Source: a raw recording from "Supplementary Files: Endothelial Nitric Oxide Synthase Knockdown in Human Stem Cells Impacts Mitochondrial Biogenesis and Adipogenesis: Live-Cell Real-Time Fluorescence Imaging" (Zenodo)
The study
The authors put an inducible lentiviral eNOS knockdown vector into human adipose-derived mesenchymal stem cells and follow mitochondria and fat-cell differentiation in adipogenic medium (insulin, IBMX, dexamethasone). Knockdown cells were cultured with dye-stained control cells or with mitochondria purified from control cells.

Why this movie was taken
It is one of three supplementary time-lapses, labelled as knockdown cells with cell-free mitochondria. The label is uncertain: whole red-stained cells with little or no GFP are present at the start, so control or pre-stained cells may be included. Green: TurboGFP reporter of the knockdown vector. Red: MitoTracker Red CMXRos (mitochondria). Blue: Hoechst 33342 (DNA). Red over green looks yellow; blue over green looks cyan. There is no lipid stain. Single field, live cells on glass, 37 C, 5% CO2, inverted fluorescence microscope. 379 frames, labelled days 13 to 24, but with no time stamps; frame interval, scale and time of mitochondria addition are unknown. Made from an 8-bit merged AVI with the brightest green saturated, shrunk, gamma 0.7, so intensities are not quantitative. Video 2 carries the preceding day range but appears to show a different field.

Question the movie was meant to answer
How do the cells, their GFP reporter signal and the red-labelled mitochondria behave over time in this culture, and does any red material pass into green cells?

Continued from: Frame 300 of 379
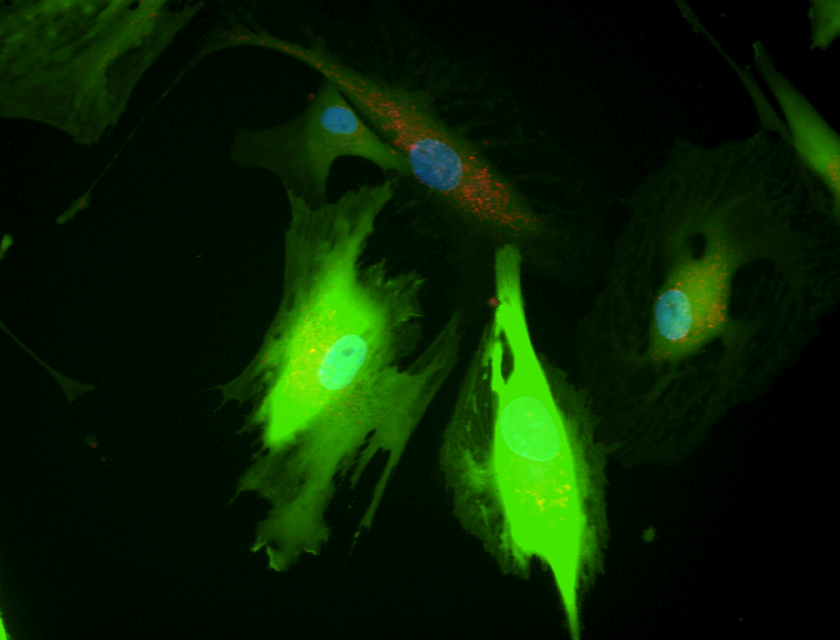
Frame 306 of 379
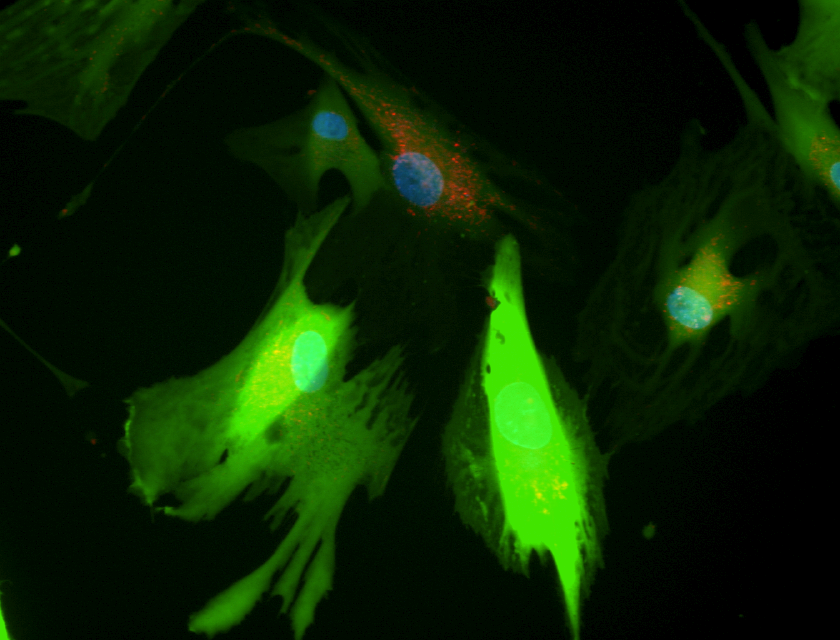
The lower GFP cell tests the space toward its neighbours once more, then turns its leading edge away. It refills the notch with a broad lamella almost at once, but its nucleus swings back by only about a quarter of its length, so the recoil of the cell body lasts even though that of the edge does not. The lamella then retracts, the upper arm narrows, and the nucleus rotates by roughly 35 degrees and shifts further to the opposite side. There a curved finger appears and a ruffling lamella spreads behind it, merging with the finger's base, while the lower foot splits into long fingers.

The MitoTracker-rich cell spreads a faint TurboGFP lamella into the contested space as the GFP cell withdraws. This strengthens, but does not prove, contact-driven repolarisation, probably a shift in Rac-driven actin assembly.

Labelled mitochondria stay beside the nucleus, leaving the new lamella nearly empty. A MitoTracker speck briefly marks the retracting edge, but it could be the cell's own. The brighter cell's slit shrinks to small pockets, unlike growing lipid droplets, and its clump remains outside.

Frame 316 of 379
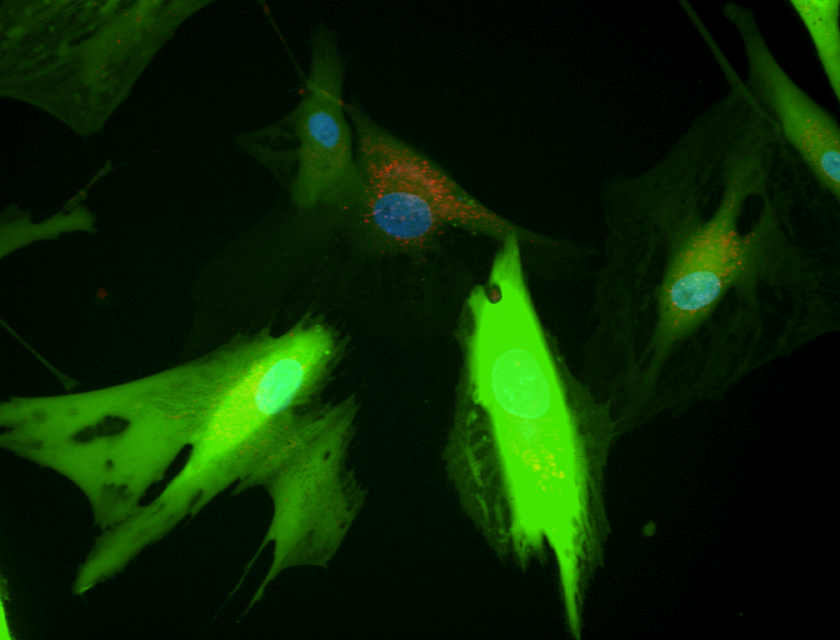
The lower GFP cell commits to the direction opposite its neighbours. Its new lamella surges out of the field, a finger beside it lengthens, and the nucleus follows slightly, while the old lower foot merges its fingers into one arm that narrows and recoils, leaving retraction fibres. Actin assembly at the front and adhesion failure behind probably drive this. Ragged TurboGFP-poor gaps open and coalesce in the stretched lamella, more like thinned or torn cytoplasm than lipid droplets. Mitochondrial threads enter only its base.

The brighter cell now offers an uptake candidate that came from another cell. Its edge grows around the outer side of the long-stationary clump, leaving it in a TurboGFP-free recess. This resembles a phagocytic cup, but a lamella flowing around a stuck remnant would look the same; closure and inward transport are not shown. The other pockets disappear.

The MitoTracker-rich cell thins its long rear process to a fibre, and its body moves toward the GFP pair. Its edge meets the brighter cell's tip, with no labelled mitochondrion followed across.

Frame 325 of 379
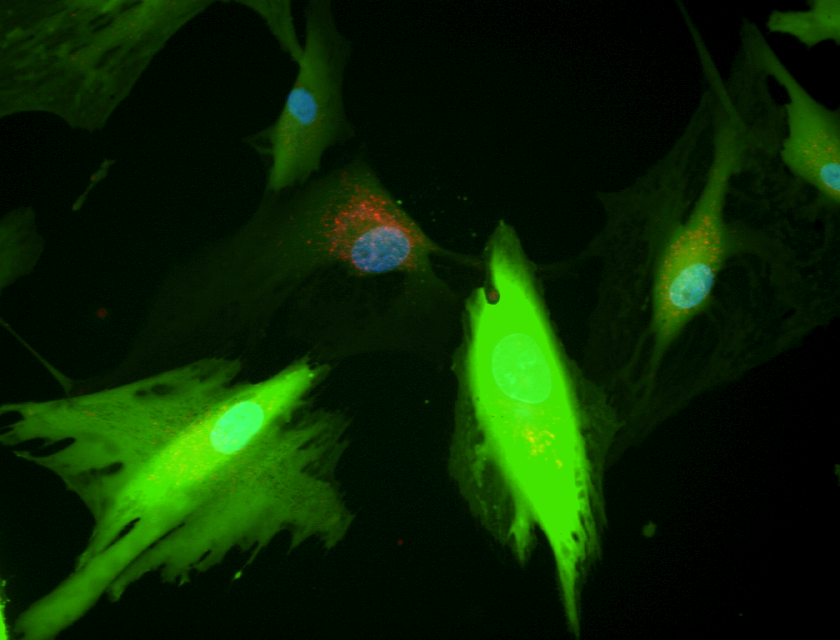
The lower GFP cell turns its front into a stable migration axis. Its finger becomes a thick arm reaching the field edge, and the nucleus follows by about one nuclear length. The old foot loses its retraction fibre, yet a ruffling lamella later fills the cleft between foot and arm, so protrusion persists there. The broad lamella closes its large gaps while others open, favouring reversible thinning over lasting tears. More MitoTracker specks enter it, consistent with transport following protrusion.

The MitoTracker-rich cell loses its rear fibre and spreads its faint lamella toward the retreating GFP cell. Its mitochondria gather beside the nucleus as its process to the brighter cell thins and empties of visible label. This suggests withdrawal rather than delivery, although none is tracked individually. TurboGFP specks remain where its edge retreated, probably shed fragments.

The brighter cell has not engulfed the clump: the surrounding recess lengthens and appears open toward the tip, weakening the phagocytic-cup interpretation.

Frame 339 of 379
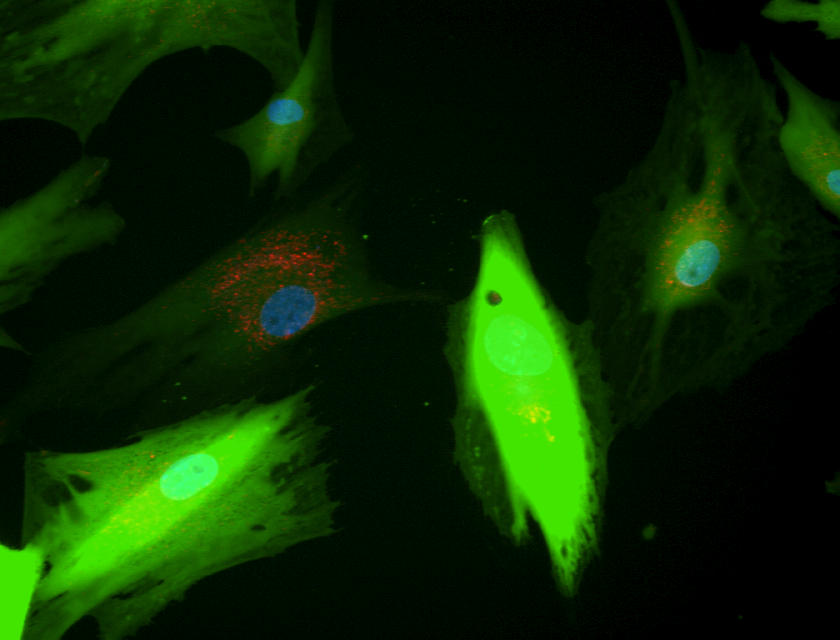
The brighter GFP cell now closes its edge around the clump, making this the main candidate for uptake of another cell's material. The recess stays open at the margin at first, then its rim seals and a compact, dim MitoTracker-containing pocket sits within the thick cytoplasm, just ahead of the nucleus. My reading of weakened engulfment was therefore premature. Actin-driven phagocytosis fits, but cytoplasm could also encircle a remnant still stuck to the glass, and no inward transport or release into the mitochondrial network is visible.

The MitoTracker-rich cell migrates away, following the lower GFP cell. Its nucleus advances nearly two lengths while its mitochondria fan out from a tight cap, and only a thin process still points to the brighter cell.

The lower cell fuses its arm into its lamella, then loses its far front as a very TurboGFP-bright cell arrives there, perhaps another contact response. At the left margin, a weakly labelled cell's process advances over a shed fragment carrying both signals; capture and overlap look alike. No cell rounds up.

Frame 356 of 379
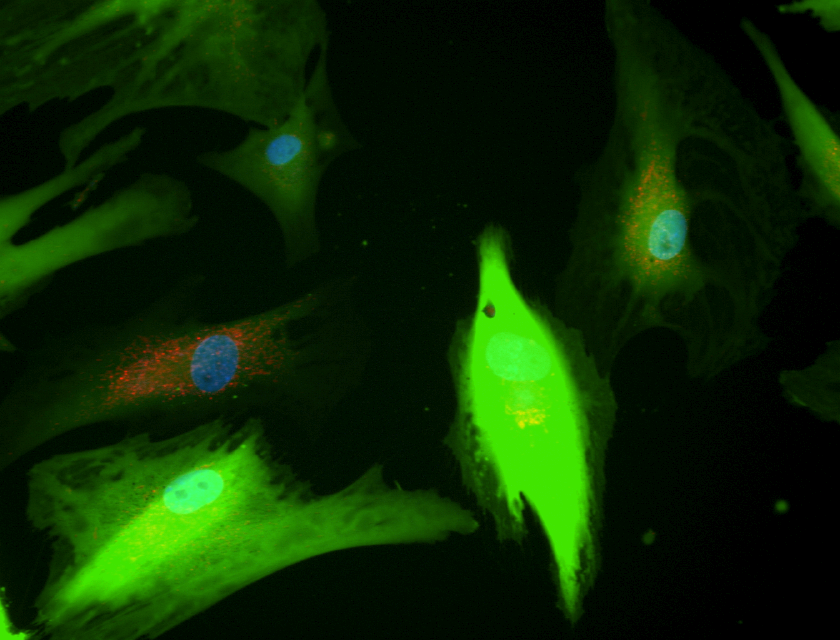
The lower GFP cell reverses polarity again. As the very TurboGFP-bright cell withdraws from its far front, the opposite edge sprouts a small projection that forks, then fuses into a long, broad arm extending almost to the brighter cell. The nucleus hardly moves and few labelled mitochondria enter the arm, so protrusion leads again. The reversal fits contact-driven repolarisation, but spontaneous switching is possible.

The brighter cell's pocket does not stay sealed. As the thick cytoplasm narrows, the pocket is left beside its margin, opens into a channel of thinner cytoplasm toward the tip, closes to a small disc for a frame, then tapers toward the edge again. A sealed phagosome should not reopen like this, so the images now favour cytoplasm lapping around a remnant on the glass; no inward transport is seen. At the left margin, two processes now flank the shed fragment, leaving it in a gap and favouring overlap over the capture I suggested.

The MitoTracker-rich cell withdraws its process from the brighter cell, moves alongside the lower cell and redistributes mitochondria along its axis. The right-hand cell's nucleus shifts away as its lower lamella retracts into a concave edge. No cell rounds up.

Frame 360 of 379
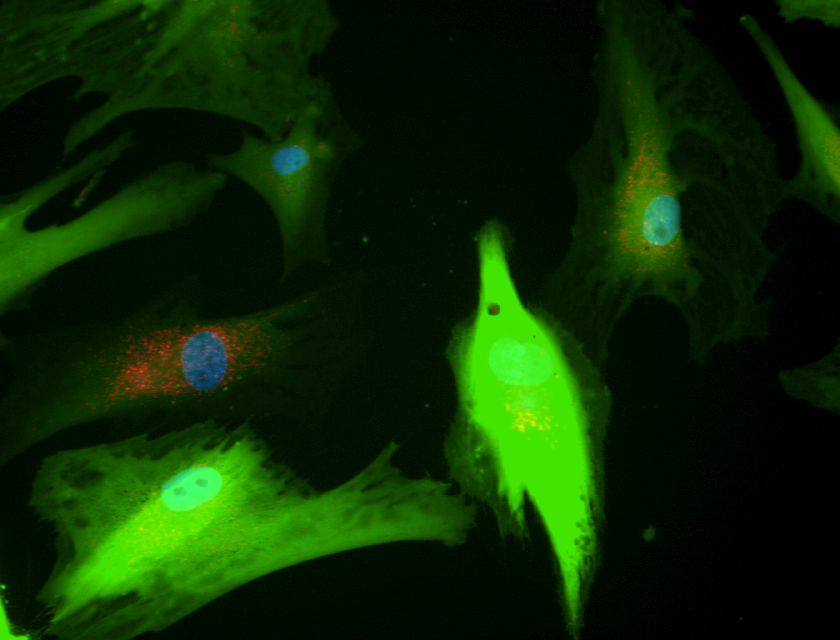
The brighter GFP cell closes around the clump once more: the pocket, which still tapered toward the cell margin, rounds up within one or two frames into a smooth disc with a dim MitoTracker core and TurboGFP-filled cytoplasm on all sides. A membrane-bound phagosome or vacuole would round like this, but the pocket has looked closed before and then opened, so a hole tightening around a remnant stuck to the glass fits at least as well. The disc hardly moves, and the cell's labelled mitochondria stay clustered behind the nucleus, merely loosening, so delivery to the network is not seen. Its single nucleus folds at the same time, a cleft dividing it into two unequal lobes, probably from rising cytoskeletal tension; no chromosomes condense.

The lower GFP cell's arm broadens at its tip, raises a new spike and meets or overlaps the brighter cell's thin lamella, again without labelled mitochondria crossing. The nucleus stays put.

At the left margin, one process advances to the small weakly labelled cell, while the shed fragment remains in the cell-free gap, further evidence against its capture. No cell rounds up.

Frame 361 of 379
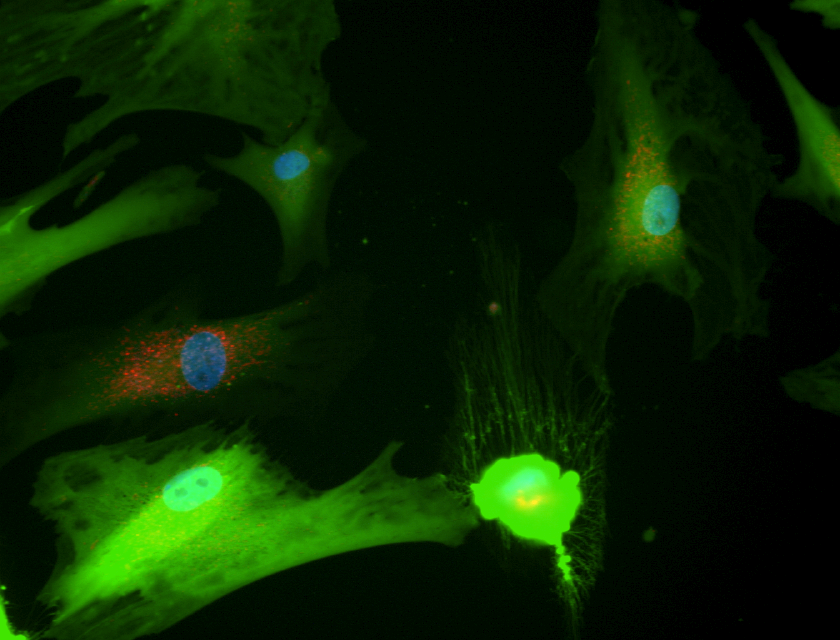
The brighter GFP cell collapses within one frame: it lets go of most of its adhesions and contracts into a thick, lobed body near its former rear, carrying its folded nucleus and its mitochondria along. Dense retraction fibres trace its old outline, its tail breaks into beads, and its rim bulges in what look like blebs, which points to strong actomyosin contraction. The Hoechst signal brightens and compacts, as a rounded-up or condensing nucleus would. Early apoptosis or another stress-induced detachment is plausible. Mitotic rounding is possible too, but no condensed chromosomes are resolved in the hazy Hoechst signal. Retained TurboGFP argues against gross membrane rupture, and this is not adipocyte rounding.

The clump stays where it was, now outside the cell among the fibres, still dimly MitoTracker-labelled and with a weak Hoechst-channel signal. My earlier case for engulfment was therefore probably wrong: the cytoplasm most likely flowed around a remnant stuck to the glass, although a vacuole left behind cannot be fully excluded. The Hoechst-channel signal suggests mixed or autofluorescent debris rather than clean mitochondria.

The mitochondria compact beside the nucleus, so their brighter overlap with TurboGFP is not uptake. The lower cell's arm stays spread beside the collapsed cell.

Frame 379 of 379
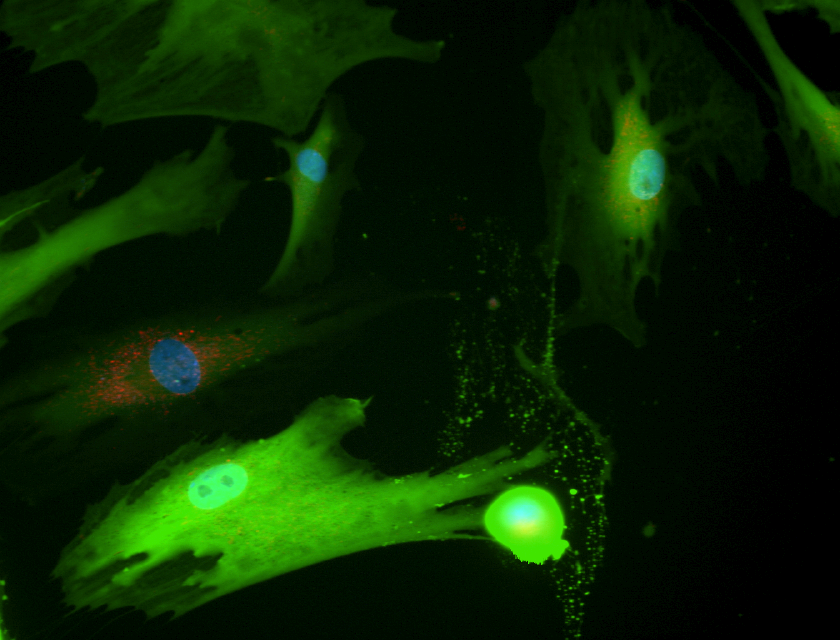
The brighter GFP cell completes its collapse into a smooth sphere, and its retraction fibres break into rows of TurboGFP-bearing beads. It keeps its reporter but shows no resolved chromosomes, division or respreading, and its Hoechst signal stays compact and grows brighter, as in a rounded or condensing nucleus. Stress-induced detachment or early death remains likelier than mitosis. If the labelled day span is right, each frame is about 40 minutes and the cell has been round for roughly half a day, far longer than an ordinary mitosis. Its MitoTracker signal pales, but neighbours dim too, so this cannot be read as depolarisation of its mitochondria.

The lower GFP cell advances over the debris, and TurboGFP specks appear along its arm. Phagocytosis is possible, but particles stuck to its surface would look the same. The arm then splits into fingers around the sphere while a new ruffling lobe grows behind. The right-hand cell also reaches into the beads, then thins to a strand with a detached-looking foot.

The clump hardly moves, reinforcing that it was stuck to the glass. The MitoTracker-rich cell's fine process stops short of it. The movie ends without demonstrated mitochondrial transfer between cells or visible adipocyte shape.

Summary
Inducible eNOS knockdown cells report vector expression with TurboGFP, while MitoTracker marks stained mitochondria. At frame 1, the cells are fibroblast-like, and GFP cells already contain thread-like, labelled mitochondria. TurboGFP rises throughout, and appears in cells that first looked unlabelled, probably through continuing expression, though compaction also brightens it.

Actin-driven protrusion repeatedly leads, with nuclei and mitochondria following later. The GFP pair overlaps at frame 1, touches again near 90, parts around 143, and touches once more from about 155 to 173, without fusing. Threads between cells form and break (118–134, 221–237). The right-hand cell sheds a MitoTracker-bright particle (by 64), returns, reels it in (142–147), and apparently engulfs it (183–186). A MitoTracker-labelled remnant settles against the brighter GFP cell by frame 195 and seems enclosed at 337–360, but its pocket reopens (348–353) and it stays behind when that cell collapses at 361. That cell ends as a sphere, probably stressed or dying, while the lower GFP cell spreads over its debris (379). Mitochondria become more dot-like, but MitoTracker signal shows no consistent fall in the cells that could be followed, apart from dimming in the last frames. No cell shows visible adipocyte rounding. Elapsed times are unknown; the labelled day span would imply about 40 minutes per frame.

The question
The movie answers partly. It clearly shows migration, changing contacts, rising TurboGFP, and redistributing mitochondrial label (frames 1, 124, 289, 379). Red-labelled material does appear to pass into a green cell once: the right-hand cell's particle is followed from the glass, along its process, into a TurboGFP-poor pocket (142–186). That cell had itself carried and shed the particle, so this shows recapture, not transfer from a control cell, and without depth information internalisation is likely rather than proven. Transfer between cells is not demonstrated. GFP cells contain labelled mitochondria from frame 1, the MitoTracker-rich cell later shows faint TurboGFP, and cell-free mitochondria cannot be identified with confidence. No bead is followed through the strand at 124. The best candidate from another cell, enclosed at 337–360, remains behind at 361–379, so it was probably stuck to the glass. Rare or unresolved uptake cannot be excluded. Without a lipid stain, early fat differentiation and rescue cannot be judged.

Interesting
First, mitochondria change from threads to scattered dots, most clearly in the lower GFP cell (frames 1, 124, 289). This could mean fission, mitophagy, phototoxicity or dye redistribution. I am confident of the pattern, not its cause. Genetically encoded mitochondrial and lysosomal markers, with unilluminated and non-targeting-vector controls, would separate these.

Second, cells shed fibres and fragments carrying MitoTracker, and one cell takes its own fragment back by a filament that reels it in (64, 142–186), resembling retrograde surface transport of particles on filopodia (PMC2518865). Shed pieces might be migrasome-like carriers or simple debris. Shedding and reeling are fairly certain; carrier identity is speculative. TSPAN4, a matrix-encoded mitochondrial tag and electron microscopy could identify them, and z-stacks with a membrane dye or pH-sensitive label could test uptake. Differently tagged donor and recipient mitochondria would tell transfer from self-recapture.

Third, GFP cells often reverse polarity near neighbours (108, 300–306, 356), suggesting contact inhibition of locomotion. Confidence is moderate, because spontaneous switching occurs too. Tracking collisions against isolated cells, with Rac/Rho sensors and eNOS rescue, would test contact dependence and any eNOS role.

